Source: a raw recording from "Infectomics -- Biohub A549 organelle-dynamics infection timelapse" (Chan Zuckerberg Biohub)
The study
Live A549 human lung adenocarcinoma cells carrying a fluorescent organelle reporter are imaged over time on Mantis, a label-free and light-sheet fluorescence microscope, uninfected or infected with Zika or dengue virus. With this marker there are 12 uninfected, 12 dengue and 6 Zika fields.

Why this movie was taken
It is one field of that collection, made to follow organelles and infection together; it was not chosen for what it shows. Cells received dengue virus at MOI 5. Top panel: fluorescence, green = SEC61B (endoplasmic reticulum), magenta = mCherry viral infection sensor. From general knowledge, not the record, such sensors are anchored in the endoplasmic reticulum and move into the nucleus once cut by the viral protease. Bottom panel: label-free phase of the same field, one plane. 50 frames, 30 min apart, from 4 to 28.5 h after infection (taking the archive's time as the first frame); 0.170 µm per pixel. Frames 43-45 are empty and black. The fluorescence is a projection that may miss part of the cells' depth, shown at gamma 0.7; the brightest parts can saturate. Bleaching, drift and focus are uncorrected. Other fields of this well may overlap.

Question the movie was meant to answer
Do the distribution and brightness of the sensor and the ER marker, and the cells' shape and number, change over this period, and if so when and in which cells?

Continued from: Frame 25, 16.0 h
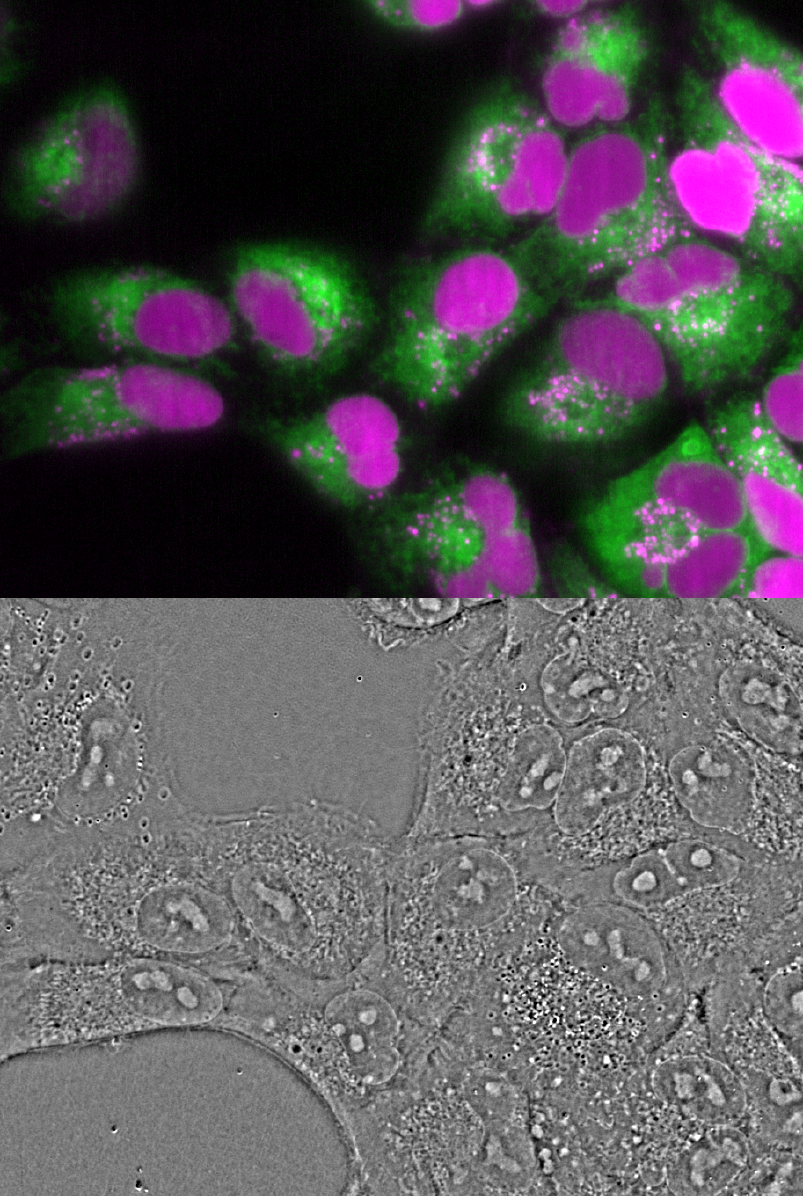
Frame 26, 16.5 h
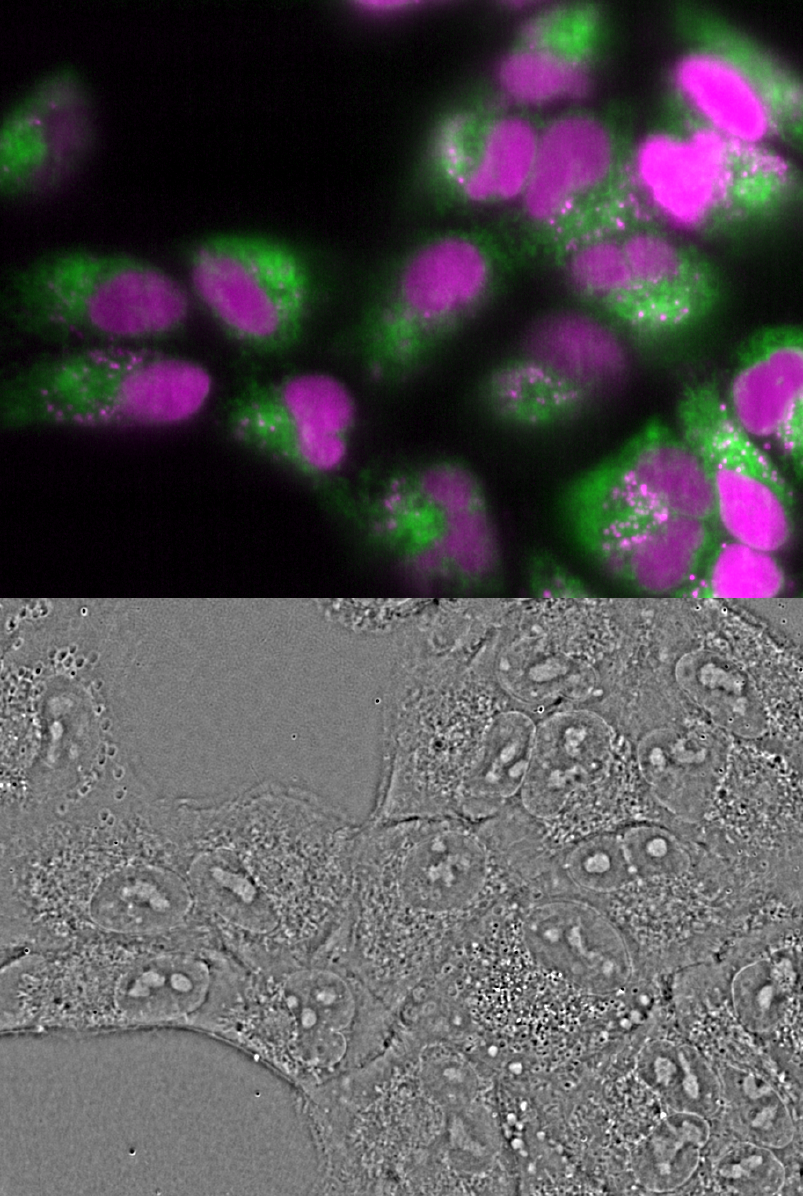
The left daughter of the bridging cell keeps crawling toward its sister. Measured against neighbouring cells, its nucleus advances about 6 µm in this half hour, and the sisters' nuclei go from roughly 35 to 27 µm apart. It stays stretched along the free edge, probably guided by tension in the actin there, since the connecting strand already seems lost.

In the upper binucleate or two-lobed cell of the island, the two nuclear lobes become rounder and press together, while each keeps its nucleolus. Local forces probably reshaped them; whether a thin bridge still joins them is unclear.

Sensor activation has not clearly changed. The dimmer mCherry in the central granule-rich nucleus and the thinner peripheral SEC61B coincide with blurred fluorescence, while phase shows intact nuclei, nucleoli and spread cytoplasm. This strengthens focal depth as the reason for the thin ER at 16 h, and argues against ER collapse or sensor loss.

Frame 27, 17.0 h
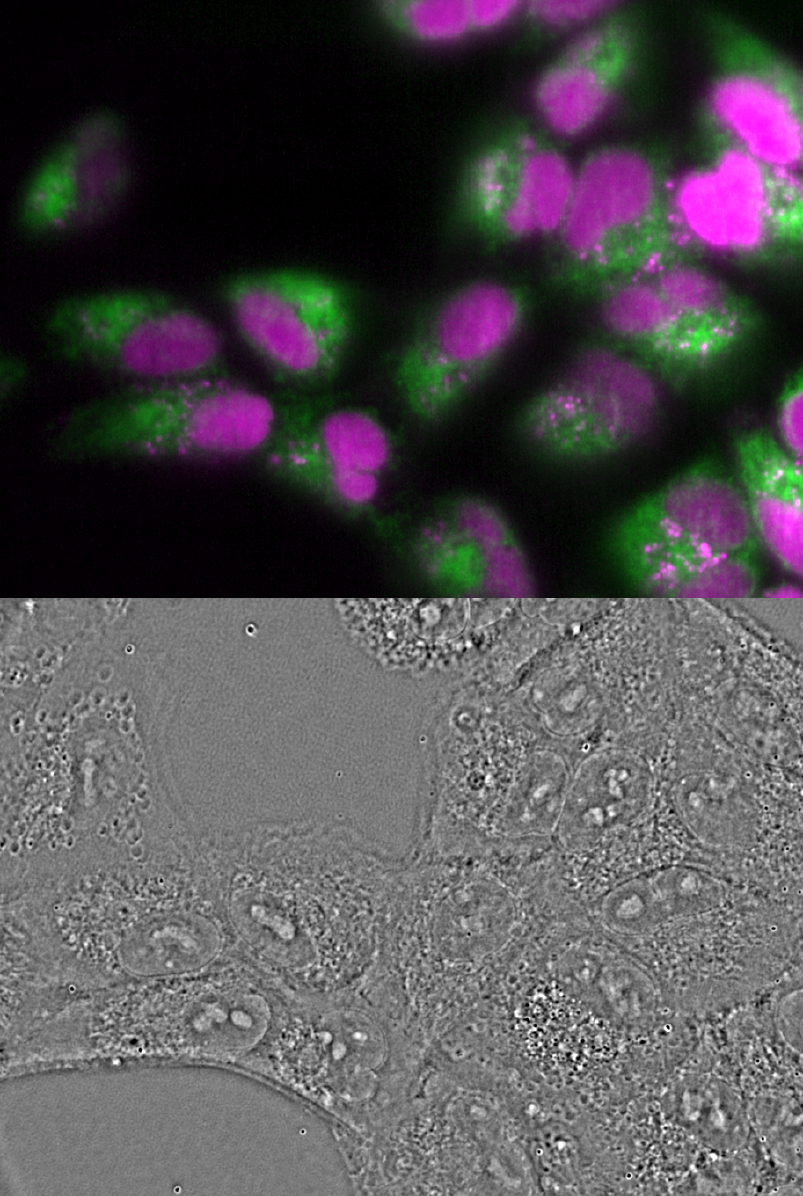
The left daughter of the bridging cell keeps crawling toward its sister at about the same pace. The whole field shifts together this half hour, so only movement relative to neighbours counts: the daughter's nucleus gains about 6 µm, and the sisters' nuclei are now roughly 22 µm apart. Steady travel along the taut free edge fits persistent actin-driven migration. The sister's notched nucleus pinches into a larger and a smaller lobe, probably squeezed by crowding or cytoskeletal tension, with no mitotic rounding.

In the upper two-lobed cell, phase now traces what looks like one elongated outline around both nucleoli. This favours a single lobed nucleus over two, although the lobes may only overlap. In the large lower-right binucleate cell, sensor puncta draw into coarser clumps, perhaps lysosomes clustering along microtubules.

Sensor activation does not visibly spread: filled nuclei stay filled and the central granule-rich nucleus stays comparatively dim. Peripheral SEC61B remains faint while cells stay spread, again giving no evidence of ER collapse.

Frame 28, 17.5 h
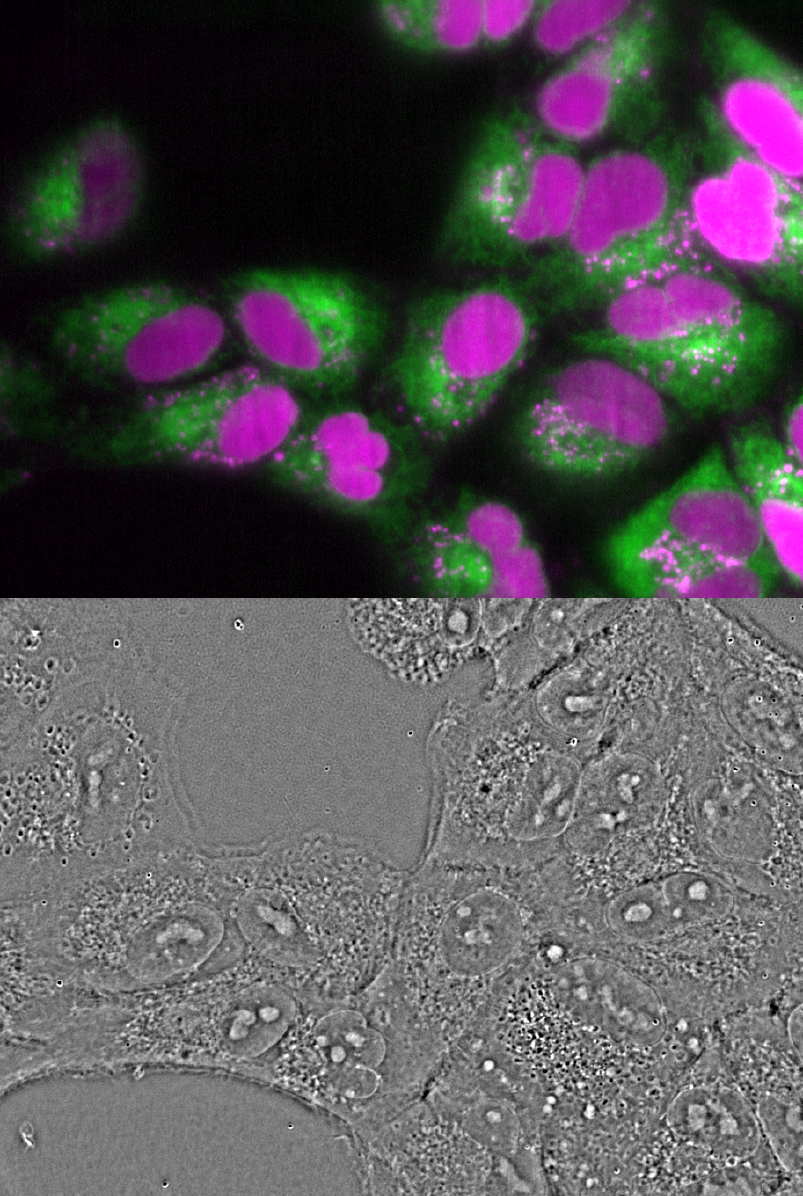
The ER proves intact: as fluorescence sharpens, SEC61B returns as a faint network reaching the thin periphery of most island cells, confirming that its fading at 16 to 17 h was focal. Most of the simultaneous mCherry gain in the central granule-rich and lower lobed nuclei is focal too. Even so, against 16 h, the last sharper time, the central nucleus and its two upper neighbours are up by roughly 10 to 20% while the gap pair is little changed, so slow cleavage probably continues there. Scattered perinuclear puncta also resolve in many cells, so they are probably not newly formed.

The bridging cell's left daughter keeps closing on its sister, its nucleus gaining almost 4 µm on neighbours and leaving the two nuclei roughly 17 µm apart. That nucleus shortens and tilts, perhaps as crowding ahead changes the load on it. The sister's nucleus now shows about three lobes, and phase outlines the lowest one nearly separately; it could be a pinched lobe or a small separate nucleus.

In the upper two-lobed cell, a seam now divides mCherry and phase shows two rounded outlines, so my 17.0 h preference for one lobed nucleus is weakened; two abutting nuclei now look more likely.

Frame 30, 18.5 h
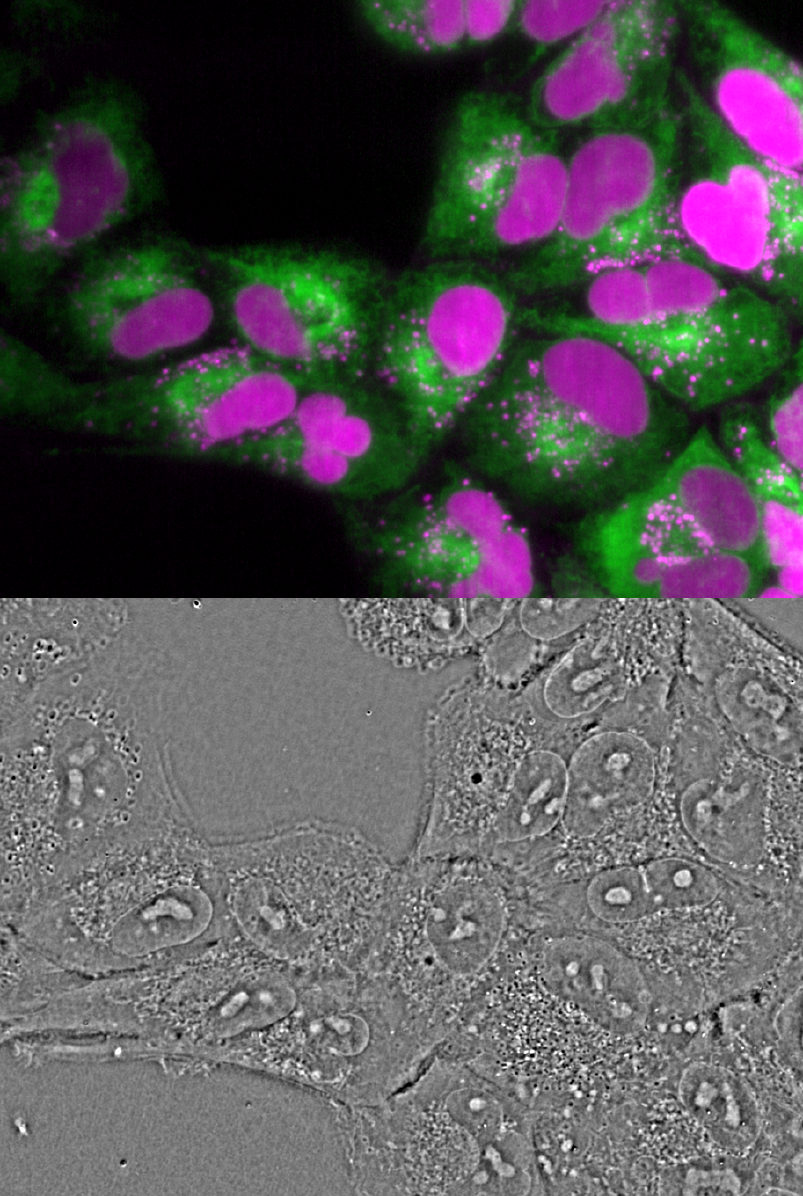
The bridging cell's two daughters have almost come together again. The left daughter's nucleus nearly stalls against its neighbours, and the sisters' nuclei close only from about 17 to 15 µm over the hour, while the cell margin trailing behind it thins, straightens and draws inward with ruffled or fibrous edges, probably rear retraction under actomyosin tension. The sister's nuclear lobes blur together at 18 h and separate again by 18.5 h, so this is probably one flexible lobed nucleus turning or deforming, although overlapping small nuclei remain possible.

In the upper two-lobed cell the mCherry seam persists and phase shows a short dividing line, further favouring two abutting nuclei.

The mCherry-poor daughter across the gap gathers SEC61B into a rounded juxtanuclear patch. Organization around the centrosome or Golgi is plausible; so is viral ER remodelling, since flaviviruses gather ER into perinuclear replication compartments, for Zika from about 16 h (PMC10754076), but no viral marker here tests it.

The central granule-rich nucleus gains mCherry as its puncta spread outward, but thin peripheral SEC61B sharpens too, so deeper focal capture could contribute and new cleavage is not established.

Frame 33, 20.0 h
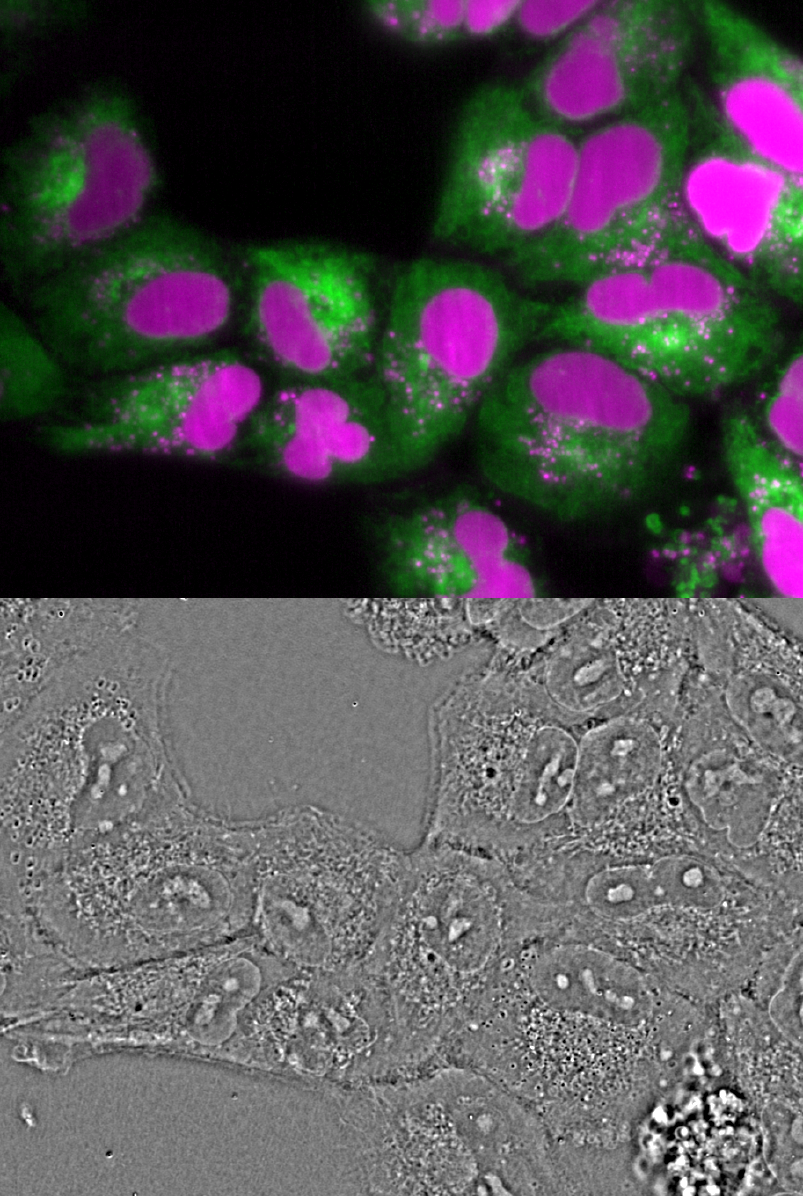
The large lower-right binucleate cell, the one with the micronucleus, dies abruptly. At 19.0 h it is still spread with both nuclei filled, though its sensor puncta have drawn into a tight clump. By 19.5 h it has collapsed into a refractile mass of blebs: its nuclei no longer retain visible mCherry, and SEC61B sits in separate rounded bodies, which dim and fragment further by 20.0 h. Blebbing fits apoptosis, with free mCherry probably leaking out (secondary necrosis) while membrane-bound puncta persist. Dengue probably contributes, because such corpses accumulate in other dengue fields but not in the uninfected ones; the defective nuclei offer another cause. Its nuclear mCherry was weaker than in surviving neighbours, so death does not track sensor filling.

The bridging cell's daughters stop converging; their nuclei drift from about 15 to 18 µm apart as the left one turns upright. In the upper two-lobed cell the seam fades to a notch, reopening the single-nucleus reading. The SEC61B patch across the gap loosens into a broader crescent; this shows rearrangement but does not exclude a viral compartment, since those also move and merge (PMC10754076). Activation elsewhere is largely unchanged.

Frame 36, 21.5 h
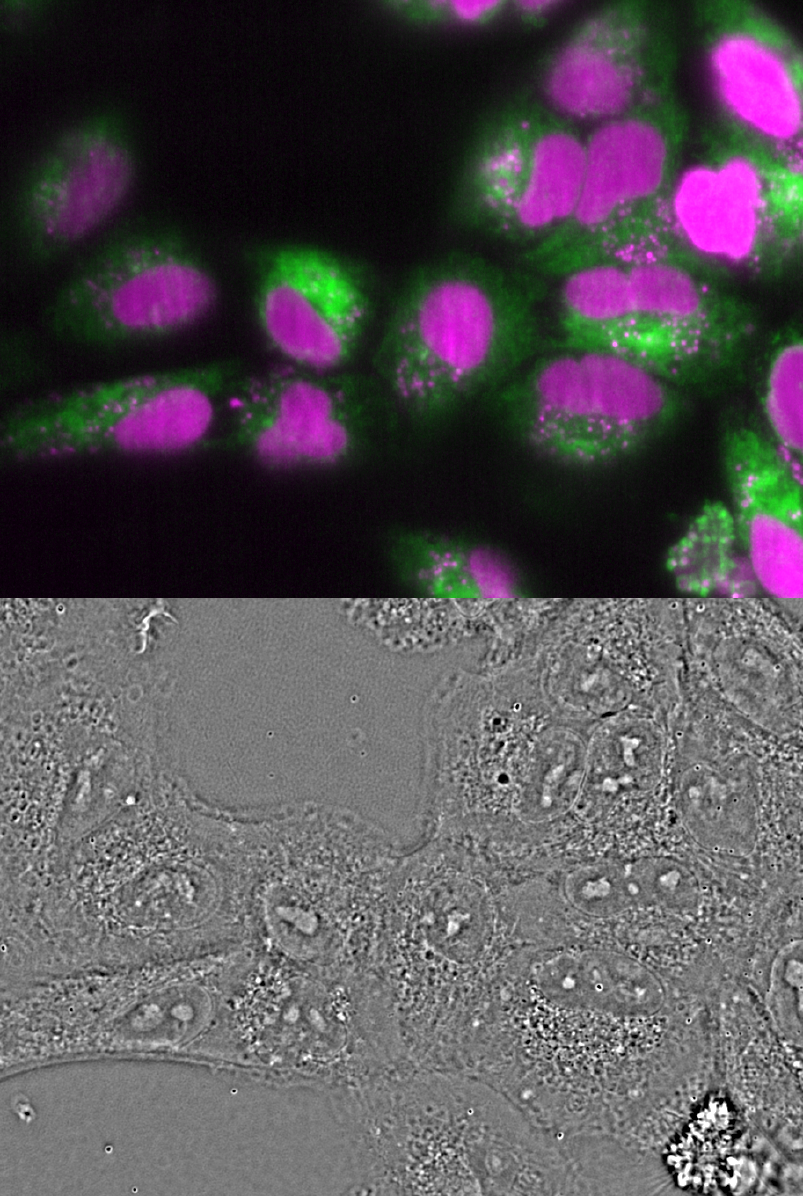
The dead lower-right cell is now condensing into a compact corpse. Its loose blebs draw together by 21.0 h into a smaller mass still trailing short processes, and by 21.5 h into a dense, refractile body where SEC61B-bearing vesicles cluster and no mCherry-filled nucleus remains. This fits late apoptotic shrinkage and detachment from its neighbours; no engulfment is visible.

The bridging cell's left daughter reverses direction. Its nucleus lengthens along the free edge and moves away from its sister, widening their separation from about 18 to 23 µm, mostly in the last hour. Its ragged rear margin smooths into a taut, concave border, probably because the cell repolarized and respread. The earlier convergence was therefore transient.

In the granule-rich island cell, sensor puncta settle into a tighter band beside the nucleus, perhaps through microtubule transport. Nuclear mCherry shows no clear spread to new cells. Peripheral SEC61B fades while phase shows spread cytoplasm, again pointing to focal depth, so the apparently brighter SEC61B cap in the gap pair's remaining compact cell may partly reflect its height.

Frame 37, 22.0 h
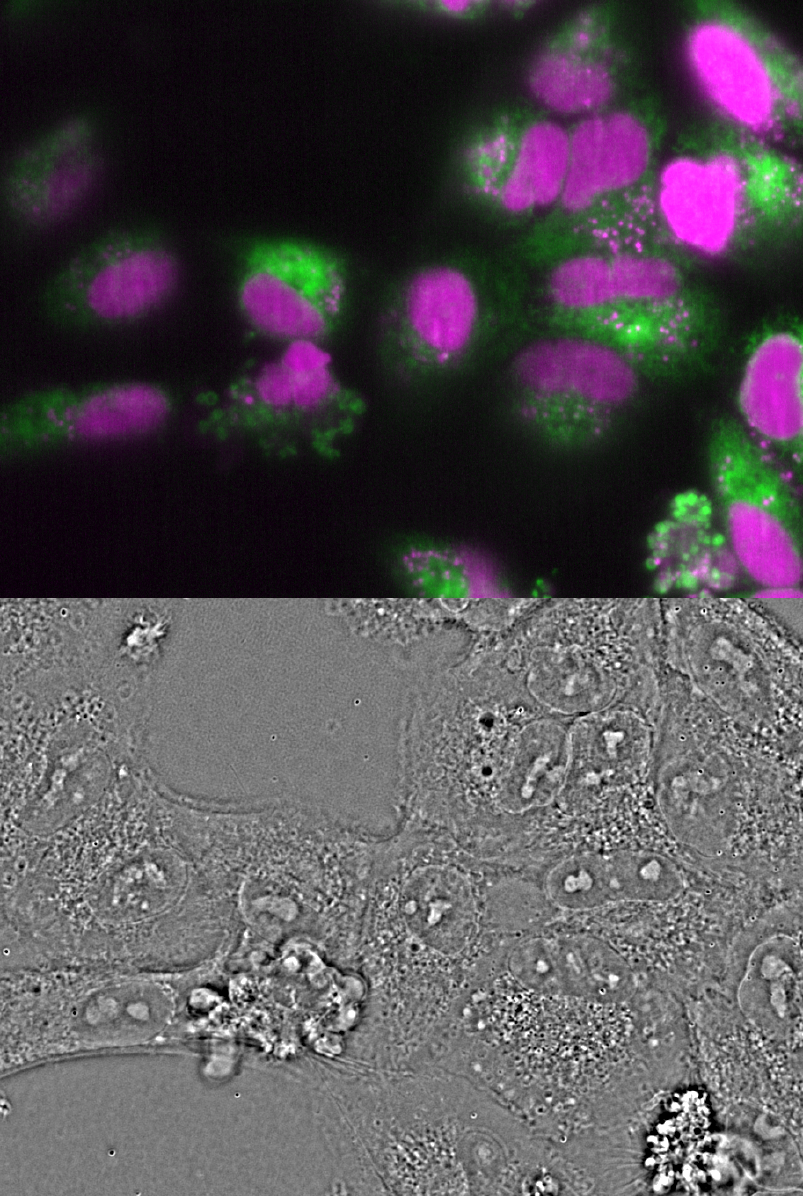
The right daughter of the bridging cell, the one with the lobed nucleus, now dies abruptly. It was spread with visible nucleoli at 21.5 h, but by 22.0 h it has contracted into refractile blebs trailing fibres, and its SEC61B network has broken into rounded, ring-like vesicles. mCherry is still held in a smaller, irregular nucleus, which argues against mitotic rounding, because mitosis in this field disperses the sensor. Apoptosis is likely, probably caught earlier than in the lower-right cell, whose nuclear mCherry was already lost when blebbing appeared. Dengue, or a defect behind the lobed nucleus, could be the cause. Its similarly mCherry-filled sister stays spread and moves further away, so filling again does not predict death.

The older corpse keeps its SEC61B-bearing vesicles; their apparent brightening may reflect higher focus, as puncta in flat cells blur. The upper two-lobed cell's nucleus now has one smooth outline around both nucleoli, favouring a single nucleus. No new sensor activation is clear.

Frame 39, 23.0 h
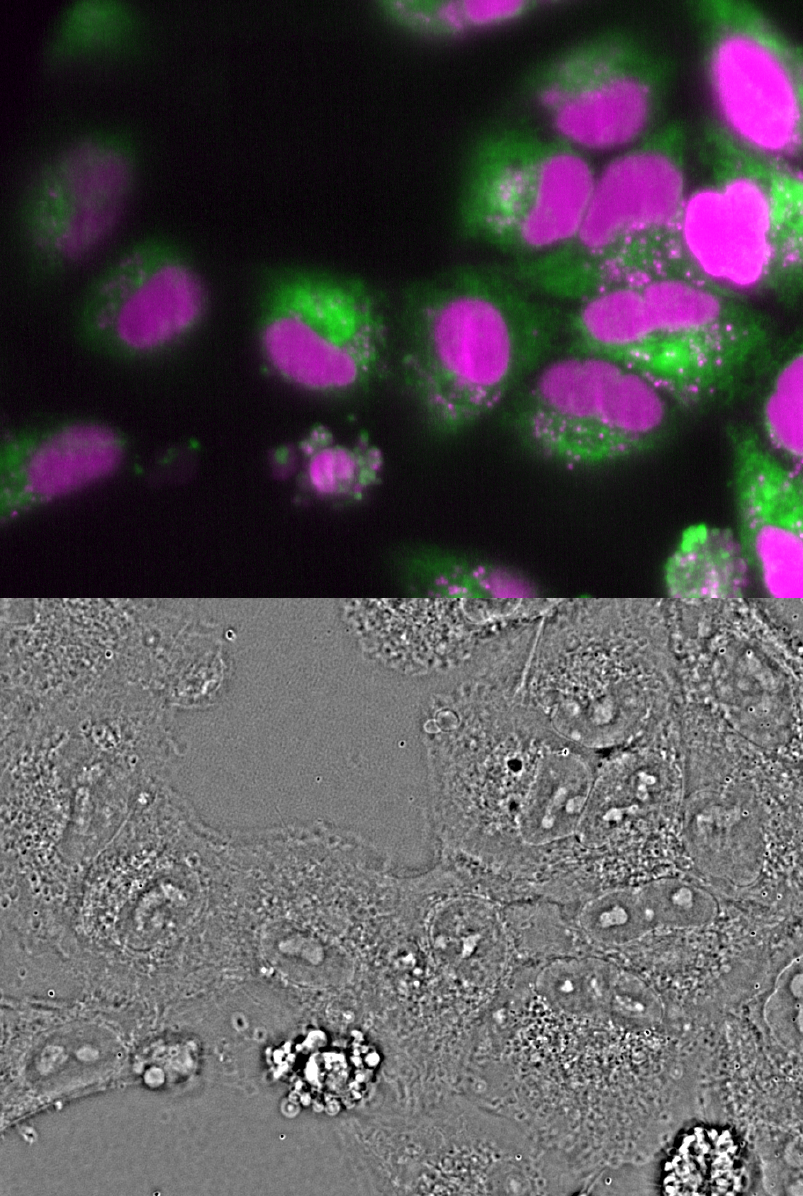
The dying right daughter of the bridging cell now breaks into apoptotic bodies. By 22.5 h it has split into a main blebbed mass, a smaller cluster beside its sister, and probably the SEC61B-ringed vesicles that appear next to a healthy neighbour. By 23.0 h the main corpse is compact, with mCherry held in a small rounded core, probably a condensed nuclear remnant. The two smaller clusters lose refractility and much of their SEC61B signal. Neighbouring epithelial cells may be engulfing them, but flattening or membrane rupture would look similar.

The surviving sister jumps about 10 µm further away by 22.5 h, then nearly stops. This probably reflects recoil as the dying cell released its adhesions, added to migration.

The upper two-lobed nucleus is notched again, and the granule-rich nucleus below it gains a crease, suggesting flexible, folded nuclei. Their mCherry brightens as puncta and ER sharpen, so focal depth could explain it; new cleavage is not established.

